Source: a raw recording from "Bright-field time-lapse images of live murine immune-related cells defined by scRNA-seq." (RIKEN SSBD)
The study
The depositors filmed single live mouse cells without labels, then isolated each with an automated cell picker and assigned its type by single-cell RNA sequencing. One set covers three cell lines (T cell, leukemia, hematopoietic progenitor); the other covers primary CD4+ T, CD8+ T and B cells from blood.

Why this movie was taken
It is one of many recordings in a collection pairing label-free images with sequencing-based cell types; it was not chosen for a particular event and may be uneventful. It shows one cell typed as the leukemia line, from a mixture of the three lines (mixture inferred from the file name). Greyscale bright field, 20x objective, one focal plane; brightness is optical contrast that depends on focus, not a reporter. 30 frames, 1 min apart, 0 to 29 min. The field is 32 x 32 µm, enlarged 4x to 0.08 µm per pixel, with fixed contrast and no averaging. The crop appears re-centred on the cell in each frame, so travel across the dish cannot be read. No treatment or stimulus is recorded; medium, temperature and substrate are unknown.

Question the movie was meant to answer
No specific question is recorded; what do the outline, shape and internal texture of this cell do over 29 min?

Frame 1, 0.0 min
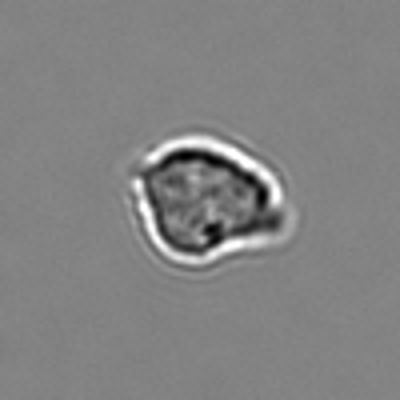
A single mouse leukemia cell, unlabelled and typed afterwards by sequencing, is being filmed alive, so its shape and texture must stand in for molecular state. In cells of this kind, a thin actin cortex pulled by myosin II lies under the membrane. Even contraction rounds the cell, whereas local actin assembly, or a local weakening that lets pressure push the membrane out, makes protrusions. A large nucleus usually fills most of the cell, leaving a narrow rim of cytoplasm for mitochondria, vesicles and lipid droplets. With no stimulus recorded, the movie can probe only how this cortex and these contents behave spontaneously over half an hour.

The cell now is asymmetric rather than round, with a body roughly 10 µm long. It extends a short, blunt process from one end, beside a slightly concave stretch of margin, and a much smaller point from the opposite end. This suggests an uneven, active cortex and perhaps a front-rear axis, but one frame cannot say whether the process is a leading protrusion, a trailing uropod or a bleb. The sharply refracting edge, weakened only at these two tips where the cell is probably thin, and the finely mottled interior fit an intact cell. A compact, high-contrast body near the concave margin could be a granule, vesicle or membrane fold; no nuclear boundary can be distinguished.

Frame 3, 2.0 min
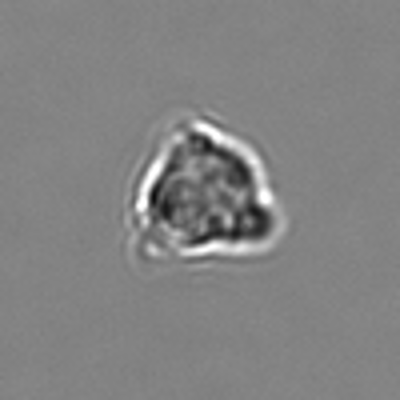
The cell remodels its cortex within a minute or so, first smoothing its outline and then pushing out again in several places. By 1 min it has taken in both the blunt process and the opposite point, leaving a compact teardrop whose narrow end lies where the process was. By 2 min it is three-cornered: a rounded knob at that same end, a new peak on the formerly smooth side, and a thin, low-contrast flap at the third corner. One end has thus stayed the narrower one throughout, but the two further corners leave a stable front-rear axis unproven.

In other cells a bleb swells within about 10–30 s and is drawn back over 1–2 min as actin cortex reforms under its membrane (PMC4632591), so this pace needs no new gene expression. The rounded knob could be a pressure-driven bleb and the thin flap an actin-driven lamella, but neither is labelled. The weaker edge contrast at 2 min may mean the cell flattened, or only that focus or tilt changed. The compact inner body probably persists near the same margin, which argues against simple rolling as the whole explanation.

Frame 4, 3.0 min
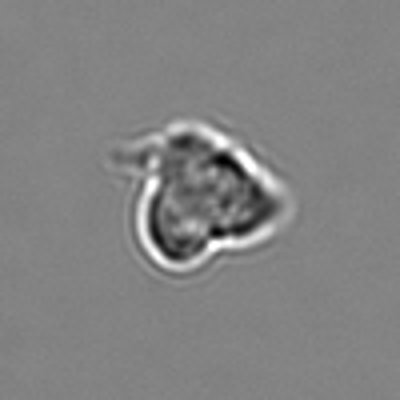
The leukemia cell keeps switching where it protrudes. Within a minute it sends out a thin, faint process, roughly 4 µm long, from a stretch of margin that was smooth at 2 min. At the old flap, a smooth, sharply edged lobe now stands. The flap either retracted or was filled as cytoplasm flowed into it; the lobe lies in much the same place, so filling is plausible. The rounded knob has narrowed to a taper, as expected if a bleb rebuilds its cortex and contracts, though tilt could also reshape it.

The new process is low in contrast and shows no granular content, so it is probably a thin, actin-filled sheet or finger, perhaps a lamella seen partly edge-on. The concave margin has deepened into a notch between lobe and taper, with the compact dark body still beside it. That persistence suggests a locally contracted cortex or a fold, and makes whole-cell rotation a less likely sole explanation.

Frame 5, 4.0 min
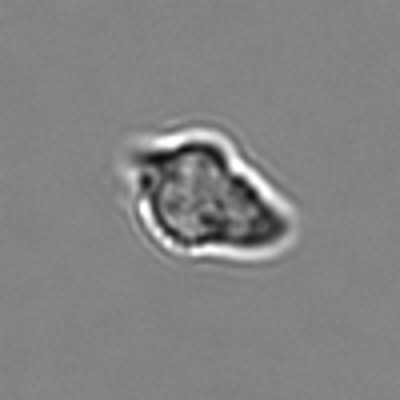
The leukemia cell gives up its large lobe and draws out along one axis, with the narrow process at one end and a broader, blunter taper at the other. The lobe's margin has pulled in and the deep notch beside it has opened almost flat, while a rounded shoulder and a new shallow indentation now shape the opposite side. Cortical myosin probably tightened around the lobe and pushed cytoplasm elsewhere, though a tilt of the cell could contribute.

The process has not gone the way of earlier ones: it is shorter, but its base is thicker and more contrasted, so cytoplasm may have entered it or it may have come into focus. A small dark spot beside its base could be a vesicle, a tiny bleb or a membrane fold. The compact body, if it is the same one, now lies about 2 µm inside the margin, which favours a granule or vesicle over the contracted fold suggested earlier.

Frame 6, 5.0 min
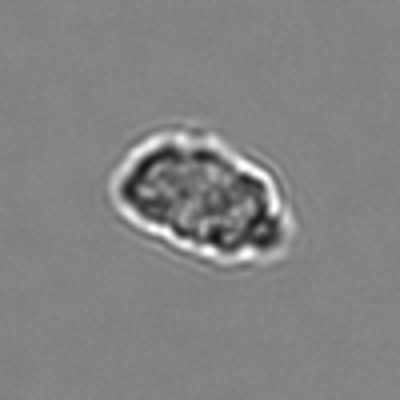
The leukemia cell evens out into an oval nearly 14 µm long, with a broad, smooth end where the thin process stood and a small knob at the former taper. Cytoplasm probably flowed into the base of the process and widened it, since the body now reaches about as far as the process did. Retraction with the body bulging beside it remains possible, because re-centring hides which margin moved. The dark spot beside the process is gone, so it was probably part of that transient fold or bleb.

The knob, about 2 µm across, is set off by a dark constriction, as if cortex had tightened around its neck. A broad front with a pinched rear would resemble a polarized blood cell with a uropod, but a bleb looks similar, and one frame cannot decide. Fine scallops along one flank suggest slack or locally contracted membrane. The candidate compact body lies near the margin again, so the earlier preference for a granule over a fold weakens. The interior keeps much the same mottling, so this reshaping brought no clear change in its contents.

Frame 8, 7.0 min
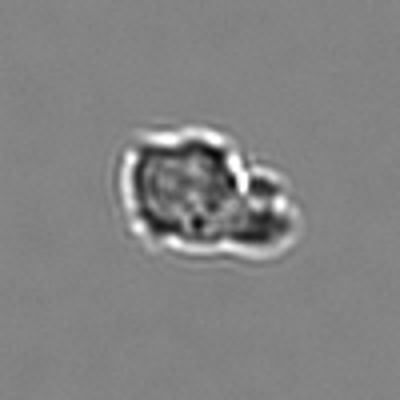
The leukemia cell divides its outline into a broad body, about 8 µm across, and a lobed extension about 4 to 5 µm long at the end that carried the knob. A shallow dip beside this end at 6 min deepens by 7 min into a sharp cleft, while overall length stays near 14 µm. The cortex probably contracted locally at the cleft, or the lobe swelled beside it; a fold or overlap of two lobes could look similar.

This end has been narrow or drawn out in every frame so far, as a process, point, knob or taper, while most other protrusions came and went. A lasting axis is therefore plausible, provided the cell has not turned over between frames. A uropod fits, but so does repeated blebbing, and without readable travel front and rear stay unassigned. Elsewhere the cortex remains restless: the broad end is smoothly rounded at 6 min, with a notch on its flank, then squared with the notch largely gone.

A compact dark spot now sits inside the margin in both frames, which again favours a granule or vesicle if it is the earlier body.

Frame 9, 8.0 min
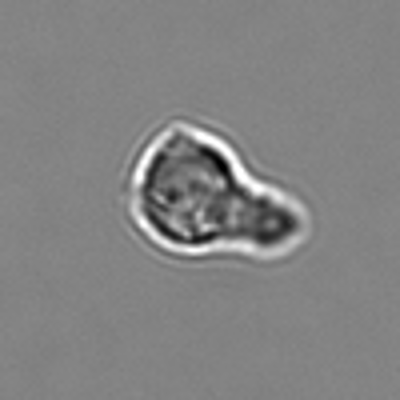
The leukemia cell resolves its lobed end into a single blunt tail, about 5 µm long, that joins a rounder body through a broad neck. The sharp cleft of 7 min has opened into a shallow curve, so it was a passing fold, a local contraction or a gap beside a bleb, not a lasting division. Cortical tension probably evened out across the body, because the squared corners and dents of the broad end have become smooth arcs meeting at one small peak, perhaps a new protrusion or a local membrane tether.

The same end has now stayed narrow since the start while its details changed, and it has drawn out into its clearest tail so far, which strengthens the case for a uropod-like tail over unrelated blebs. In migrating T cells the microtubule-organizing centre lies behind the nucleus, in the uropod (PMC2808253), so the nucleus should sit ahead of such a tail, but no nuclear boundary is clear here.

A dark spot now lies nearer the broad end, roughly 3 µm from the earlier one. Contents may have shifted or the cell tilted, or this may be a different granule. Short parallel streaks beside it could be membrane folds.

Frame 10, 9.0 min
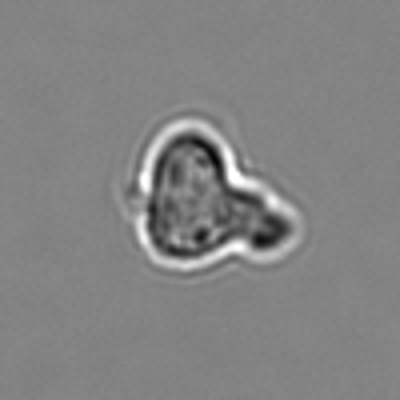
The leukemia cell keeps its tail while the rest of its body reshapes, narrowing along the tail axis to about 6 to 7 µm and lengthening across it to about 10 µm. Cortical contraction along the flanks probably pushed cytoplasm sideways, although a tilt could also contribute. The small peak of 8 min has become a smooth dome, so it was a passing protrusion or tether that retracted or was filled in. The margins now bend more sharply into the tail, which suggests tighter cortex around its neck.

Opposite the tail, a faint process about 1 to 2 µm long interrupts the sharply refracting edge. It could be a thin actin-rich lamella, which would fit a front opposite a uropod, or a small bleb or some attached material. It appears close to where the streaks lay, so unfolding membrane may have supplied it.

A compact dark spot now sits near the margin beside the neck, about 4 µm from the earlier one; whether it is the same granule is unclear.

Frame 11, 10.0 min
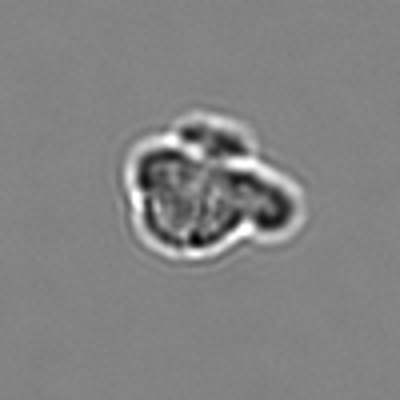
The leukemia cell pulls in its dome and puts out a cap, about 5 to 6 µm wide and 2 to 3 µm tall, at that flank beside the tail. A refracting boundary separates cap from body except at a narrow gap, as if cytoplasm had squeezed through a local opening in the cortex. A pressure-driven bleb fits that neck, but the dome's tip pinched off by a contracting band, or a ruffle folded over the margin, could look the same.

The body meanwhile shortens across the tail axis and widens along it to about 8 µm, so the previous minute's elongation was transient. The faint process opposite the tail is gone, leaving a slight dent, which weakens the idea of a lasting front there. The tail persists as a rounder knob, still consistent with a uropod.

The dark spot stays within about 1 µm but now touches the margin, so it is probably the same granule or fold. Faint streaks between it and the cap's neck may be membrane creases.

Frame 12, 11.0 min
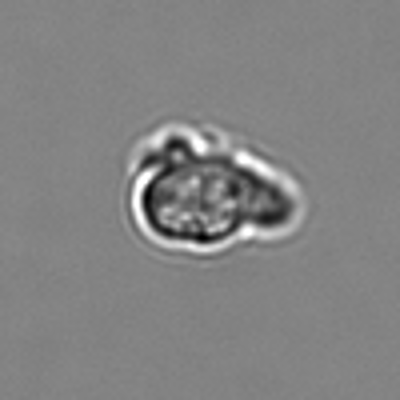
The leukemia cell takes back most of its cap within a minute and forms smaller protrusions on the same flank. A faint bump about 1 µm across remains near the old neck. About 2 to 3 µm farther from the tail, a knob 2 to 3 µm wide now joins the body, with a thin flap beside it along the margin. Contracting cortex probably pushed cytoplasm back into the body, while new blebbing or actin assembly raised the knob. The knob could also be the cap's far part, retained or shifted. This break-up into pieces makes a single-necked bleb less convincing than at 10 min and a folding ruffle more plausible.

The body is now a smooth oval, about 7 to 8 by 6 to 7 µm, and the tail a blunt cone, so a uropod-like axis persists through the flank's remodelling. Internal mottling stands out about half again as strongly as at 10 min, without a coarser grain: the oval might be the nucleus-rich region, but focus could explain this. The marginal dark spot persists, and another lies near the tail's neck.

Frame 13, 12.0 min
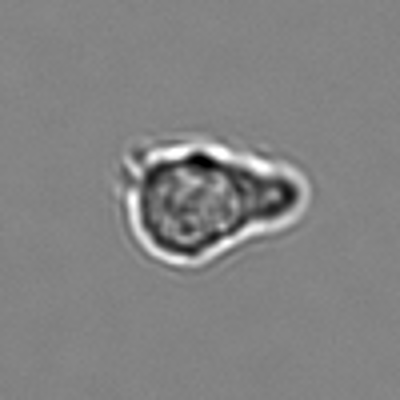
The leukemia cell reabsorbs the knob and bump from its flank within a minute and becomes a compact pear, with a rounded body about 8 µm across that narrows smoothly into the tail. Cortical contraction probably returned their contents to the body, widening it across the tail axis. A dense, wedge-shaped thickening on that flank could be gathered cortex or folded membrane left by the retraction. The opposite margin now comes to a blunt corner, so tension is still uneven.

A faint, thin process remains near the end away from the tail, close to the 11 min flap. It is probably that flap's remnant, or a new lamella, and keeps a front opposite the tail possible.

The tail is slimmer, about 3 µm wide, and still uropod-like. Curved lines across its neck bound the mottled body, perhaps the nuclear edge, though overlapping membrane could look similar. A dark spot now sits 1 to 2 µm inside the margin; if it is the earlier one, a granule is likelier than a fold.

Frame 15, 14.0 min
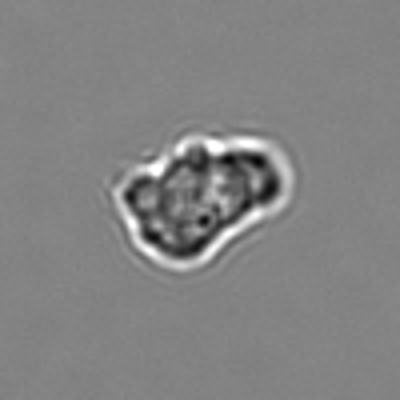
The leukemia cell trades its pear shape for two lobed ends. By 13 min the slim tail has shortened and broadened from about 3 to 4–5 µm, with a sharp notch at its neck that opens by 14 min. Cytoplasm probably flowed into the tail as its cortex relaxed, though tilt could also widen it. The faint process at the opposite end is gone by 13 min; by 14 min a pale-centred lobe 2–3 µm across has pushed out there, either a bleb or a new front. With both ends lobed, the case for a stable uropod weakens, although the tail end still persists.

The wedge-shaped thickening becomes lumpy, then a knob 1–2 µm wide, so it was probably gathered membrane or cortex that unfolded or re-inflated. Curved lines now bound the mottled centre toward both ends, as a nucleus might, but folds remain possible. A dark spot touches the margin at 13 min and sits about 2 µm inside at 14 min, favouring a mobile granule if it is one object.

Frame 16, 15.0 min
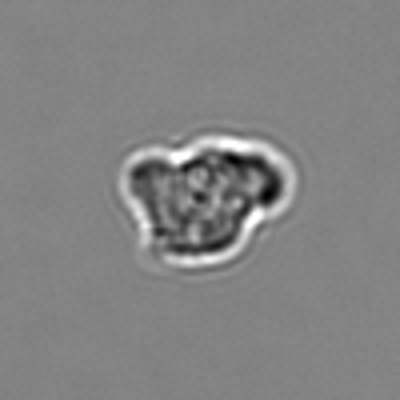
The leukemia cell absorbs its flank knob into a smooth dome and reshapes both ends, leaving a broad body between two blunt lobes. Cortex probably contracted around the knob and returned its cytoplasm, although tilt could hide it. The lobe opposite the tail now leans toward that flank and widens to about 3 µm, and mottling runs into it without the dark boundary seen at 14 min. Cytoplasm filling a bleb would look like this, and the loss of that boundary weakens its reading as a nuclear edge.

The tail keeps its position but bends away from a newly sharpened notch at its neck, which suggests renewed local contraction and keeps a uropod possible. At the body's corner between the lobe and the far margin, the refracting edge breaks at a faint bulge 1–2 µm across, probably a thin lamella or young bleb.

The dark spot, if the same, has moved about 2 µm to lie over 3 µm inside the outline, favouring a granule over a marginal fold.

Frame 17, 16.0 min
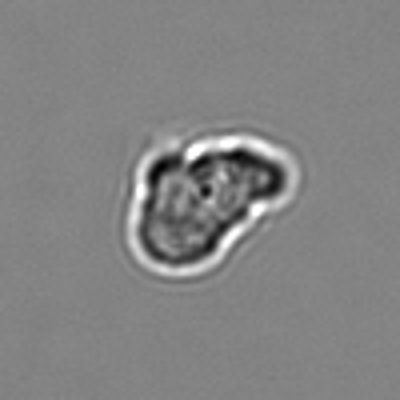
The leukemia cell moves its main bulge opposite the tail from the old lobe to the neighbouring corner, becoming a bent oval about 13 µm long. The corner with the faint bulge at 15 min is now a broad, smooth, sharply edged end filled with mottled cytoplasm, over 1 µm farther from the central dark spot. The lobe has shrunk toward the body to a short corner. Contraction there probably drove cytoplasm into the weaker corner, which fits a growing bleb or a lamella being filled; a tilt could contribute.

A narrow cleft now separates the lobe's remnant from the domed flank, where faint material 1–2 µm across extends outside the broken edge, perhaps a thin lamella or membrane slack from the retraction.

The tail stays a blunt cone, and its neck notch has opened, so that indentation was brief. A lasting tail opposite a shifting bulge keeps a uropod plausible. The dark spot has moved only about 0.5 µm and looks rounder, which further favours a granule, though sharper focus may contribute.

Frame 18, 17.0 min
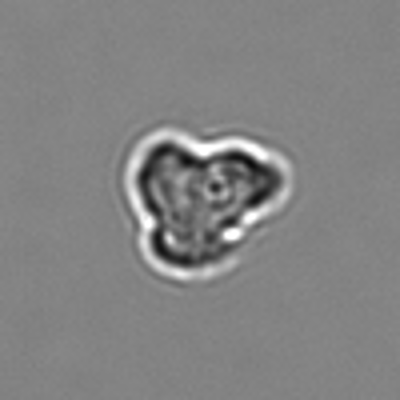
The leukemia cell sends its bulge back toward the lobe that was shrinking at 16 min, and becomes three-lobed. That lobe now swells outward as a rounded, mottled end over the site of the faint material, so the material was more likely a thin lamella or young bleb than slack left by retraction. The narrow cleft beside it has opened into a broad dip.

The rival end is being narrowed: indentations on both sides set off a cap about 7 µm wide and 3 µm tall, whose edge fades on the tail side, as a thin flap would. Cortical contraction at its base probably drove cytoplasm into the reopened lobe, although a fold or tilt could mimic this. Such see-sawing fits shared internal pressure escaping wherever the cortex is weakest.

The tail persists but is more pointed, again uropod-like. The dark spot moves only about 1 µm and now has concentric rings, as a small, slightly defocused refractile granule would; a membrane fold is less likely.

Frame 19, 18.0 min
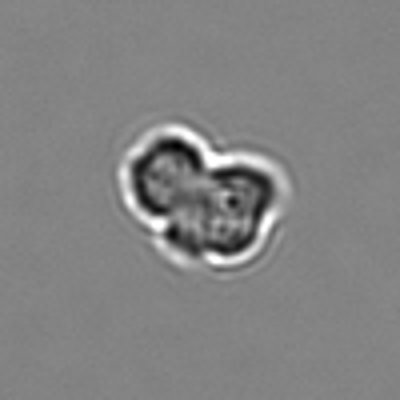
The leukemia cell pinches into two unequal lobes, probably as cortex contracts around its waist and squeezes cytoplasm to either side. The lobe opposite the tail becomes nearly round in outline, about 6 µm across, as its dip beside the flank sharpens into a cleft and a notch faces it across a waist of about 5 µm. Smooth mottling runs through that waist, so the lobes still appear connected. Given the recent see-sawing and no visible mitotic rounding, a transient constriction is likelier than division, although overlapping lobes could mimic it.

The rival cap shrinks to a faint-edged strip 3–4 µm wide beside the notch, while a rounded bulge fills the former indentation between cap and tail. Cytoplasm from the cap probably entered this bulge. The tail broadens and loses its point, so a stable uropod is less convincing than at 17 min. The compact dark spot persists on the tail side of the waist, still best explained as a granule, though its rings are less complete.

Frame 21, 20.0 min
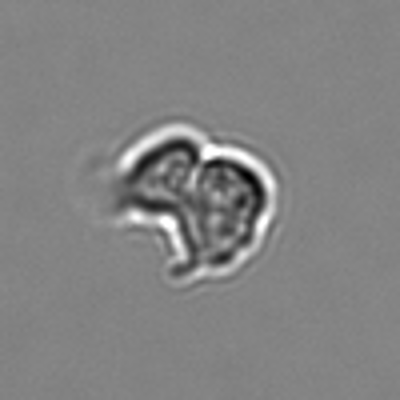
The leukemia cell first smooths its waist without widening it much, then folds sharply between its two lobes. By 19 min the faint-edged cap strip is gone, one cleft is shallower and the other has opened into a broad concavity. The waist is still about 5 µm across, so the 18 min pinch has stopped tightening, which argues against steady progress toward division. By 20 min a cleft about 2–3 µm deep cuts in near the old waist, opposite a strongly concave margin. Cortex may have contracted again there, though a fold or overlapping lobes could look similar.

The lobe opposite the tail now tapers outward, its edge dissolving into faint material that extends 3–4 µm further. Faint material at that lobe's corner at 19 min may have been its start. A thin lamella, or a process leaving the focal plane, is likelier than rupture, because the rest of the cell keeps its sharp edge and mottling. Where the concave margin meets the main body, a hook-like process 1–2 µm long has appeared, probably a small ruffle or filopodium.

The tail has merged into a rounded, partly scalloped body, so a lasting uropod is no longer supported. The dark spot, if the same granule, stays near that end.

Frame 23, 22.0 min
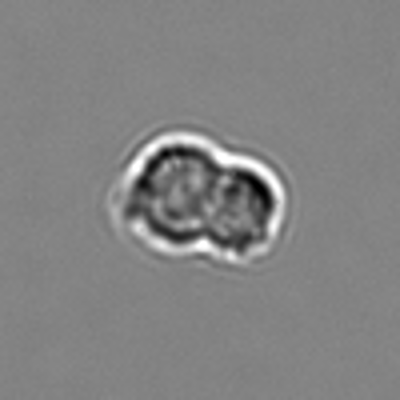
The leukemia cell draws in its frayed end within a minute and folds hard on its concave side, then opens out again as volume appears to pass from one lobe to the other. By 21 min the lobe that had tapered into faint material is a closed oval with a sharp edge, which makes rupture less likely still. The concave margin has closed to a narrow cleft about 3 µm deep, while the opposite cleft has opened to a shallow dip, leaving a waist of about 4–5 µm. The hook is gone, and the main body stretches to about 9 µm across the lobe axis with a faint, thin-edged tip, perhaps where the hook was absorbed.

By 22 min that body has shortened to about 6 µm while the opposite lobe has broadened from about 6 to 7–8 µm. Cortical contraction probably drove cytoplasm through the waist, although tilt could mimic this.

Both indentations are now dents about 1 µm deep or less, so the deep folding was transient. The waist has widened to nearly 6 µm and is still mottled, again arguing against division. A faint flap about 1 µm wide fringes the broader lobe's end, probably new lamella. Several dark spots complicate tracking the granule.

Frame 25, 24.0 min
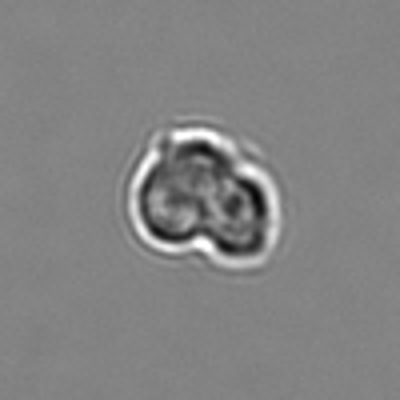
The leukemia cell pushes a new protrusion out of its own waist, then fills it and folds more deeply on the opposite side. By 23 min the shallow dent on one flank has become a peak about 3 µm tall on a 5 µm base, with mottled cytoplasm inside and a faint, ragged tip. By 24 min it is a smooth, sharply edged dome merged with the broader lobe. A thin actin-rich sheet was probably filled by cytoplasm, though a bleb or a tilting fold remains possible.

Across from it, the margin flattens at 23 min, then forms a distinct notch, while the cell's length hardly changes from about 11.5 µm. Cortical contraction there could have supplied the dome, but the lobes did not visibly draw together end to end. A protrusion growing from the waist is a further argument against a division furrow.

The end flap has dwindled to a faint break in the lobe's corner by 23 min and is gone by 24 min, but a gap in the dome's edge and faint material beside it suggest fresh thin membrane. A dark spot stays in the tail-side lobe, moving only about 1 µm, so one granule is again plausible.

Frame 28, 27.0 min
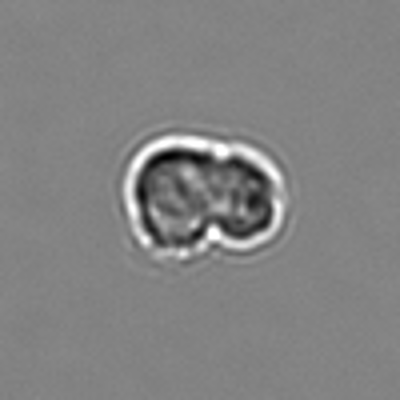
The leukemia cell loses its waist almost completely, then pinches again, first from both sides and then mainly from one. By 25 min both indentations have nearly flattened into a compact, blunt triangle, so the folding at 24 min was reversible, which again argues against a division furrow. At 26 min a sharp cleft separates the dome from the tail-side lobe, and a broader notch has returned opposite it. By 27 min the cleft is shallow while the opposite notch has sharpened, leaving a mottled waist about 5–6 µm wide. Repeated contraction near one site suggests a persistent weak or myosin-rich zone, or cortex bending between stiffer contents such as the nucleus, though overlapping lobes remain possible.

Protrusions are equally brief. A dark knob 1–2 µm wide on the tail-side lobe, probably a small bleb, is gone by 26 min. A gap in the other lobe's edge becomes a ragged flap 3–4 µm wide, probably lamella, which has mostly drawn in by 27 min, leaving a beaded edge. The dark spot stays in the tail-side lobe, now nearer its end, consistent with a granule carried by cytoplasm.

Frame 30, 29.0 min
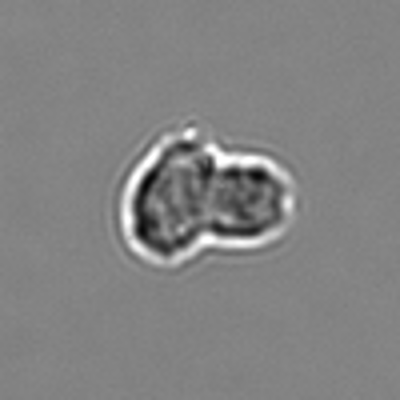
The leukemia cell keeps its two-lobed form to the end of the recording while moving its protrusions again. By 28 min the lobe opposite the tail has taken in its beaded edge and rounded up smoothly, while a thin, open-edged flap peels from the corner of the tail-side lobe. By 29 min that flap is gone and the tail-side lobe is a closed oblong. The opposite lobe has narrowed along the cell axis and lengthened across it from about 8 to 9–10 µm, ending in a faint-edged tip with a small bead, probably new lamella or a young bleb.

One waist notch opens as the other sharpens, but the waist stays mottled and about 5 µm wide, so alternating contraction or bending still fits better than division. A rounded mottled region in the opposite lobe at 28 min could be the nucleus, but it gives way to streaks within a minute. Several dark patches now make the granule untraceable.

Over 29 min the cell stays intact and continually remodels its cortex. One end stayed drawn out for most of the first 17 min, but no stable front or tail remains, and neither division nor death is visible.

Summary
This mouse leukemia cell remodels its surface continually while staying intact. In such cells, a myosin-tensioned actin cortex encloses pressurized cytoplasm and a large nucleus. Local contraction, cortical weakening or actin assembly probably produced the changes seen here, though none was labelled. From 0 to 17 min, one end stayed narrow or drawn out, first as a process, point, knob or taper, then as a lobe or tail (lobed and cleft at 7 min, slim at 12 min), resembling a uropod. Meanwhile the flank and opposite end put out and took back processes, lobes and flaps, usually within a minute or two. At 18 min it pinched into two lobes joined by a mottled waist of about 5 µm, and by 20 min the tail had merged into one lobe. The waist then folded deeply (20–21 min), reopened, sent out its own protrusion (23 min), almost vanished (25 min) and returned. At 29 min the cell was still two-lobed, with no visible division or death.

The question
The movie answers the descriptive question clearly for outline and shape, and only partly for internal texture. The outline changes at every one-minute step, and the shape passes from an asymmetric oval (0 min) through a tailed pear (12 min) to a two-lobed form (18 and 29 min), with reversals between. Projected area stays near 72 µm², with a spread of about 5%, so the cell reshapes without obvious swelling or shrinkage. Length stays at about 10–14 µm. The interior stays mottled; its contrast rises and falls (strongest at 11 min, weakest at 9 and 29 min) without a clear trend, and focus and tilt could explain that. A dark spot, probably a granule, recurs but cannot be followed with certainty, and no nuclear boundary is reliable. The movie cannot show mechanism, migration, or whether this behaviour typifies leukemia cells. Three other cells of the line, filmed the same way, also changed outline continually, but none held a comparable mid-cell waist in the frames sampled.

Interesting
1. The waist is present from 18 to 24 min, nearly absent at 25 min and back from 26 to 29 min, mostly about 5–6 µm wide and without progressive narrowing. This could mark a myosin-rich zone, or cortex bending beside a stiff nucleus. The recurrence is fairly sure; the shared site is less so, because the cell may turn, and overlapping lobes remain possible. Imaging labelled myosin II and DNA in three dimensions, with and without blebbistatin (using a non-phototoxic form), would test this.

2. The tail-like end persists for about 17 min and then disappears, which could mean that polarity is unstable without a guiding cue. Some chronic lymphocytic leukemia cells polarize spontaneously in culture (PMC7010256), and T-leukemia cells lose stable uropods when their microtubules are disrupted (PMC2808253). Confidence is moderate for persistence and low for uropod identity. Labelling ERM proteins or CD44 and microtubules, recording uncropped travel, and adding a chemokine gradient would test it.

3. Faint flaps or bulges are sometimes followed by mottled lobes at the same place (15–16, 16–17 and 23–24 min), as if actin-rich sheets open sites that cytoplasm then fills. Others simply draw in (12–13, 26–27 and 28–29 min), and blebs or tilt could look similar, so confidence is low. Imaging F-actin and membrane every few seconds, with Arp2/3 inhibition, would separate these.

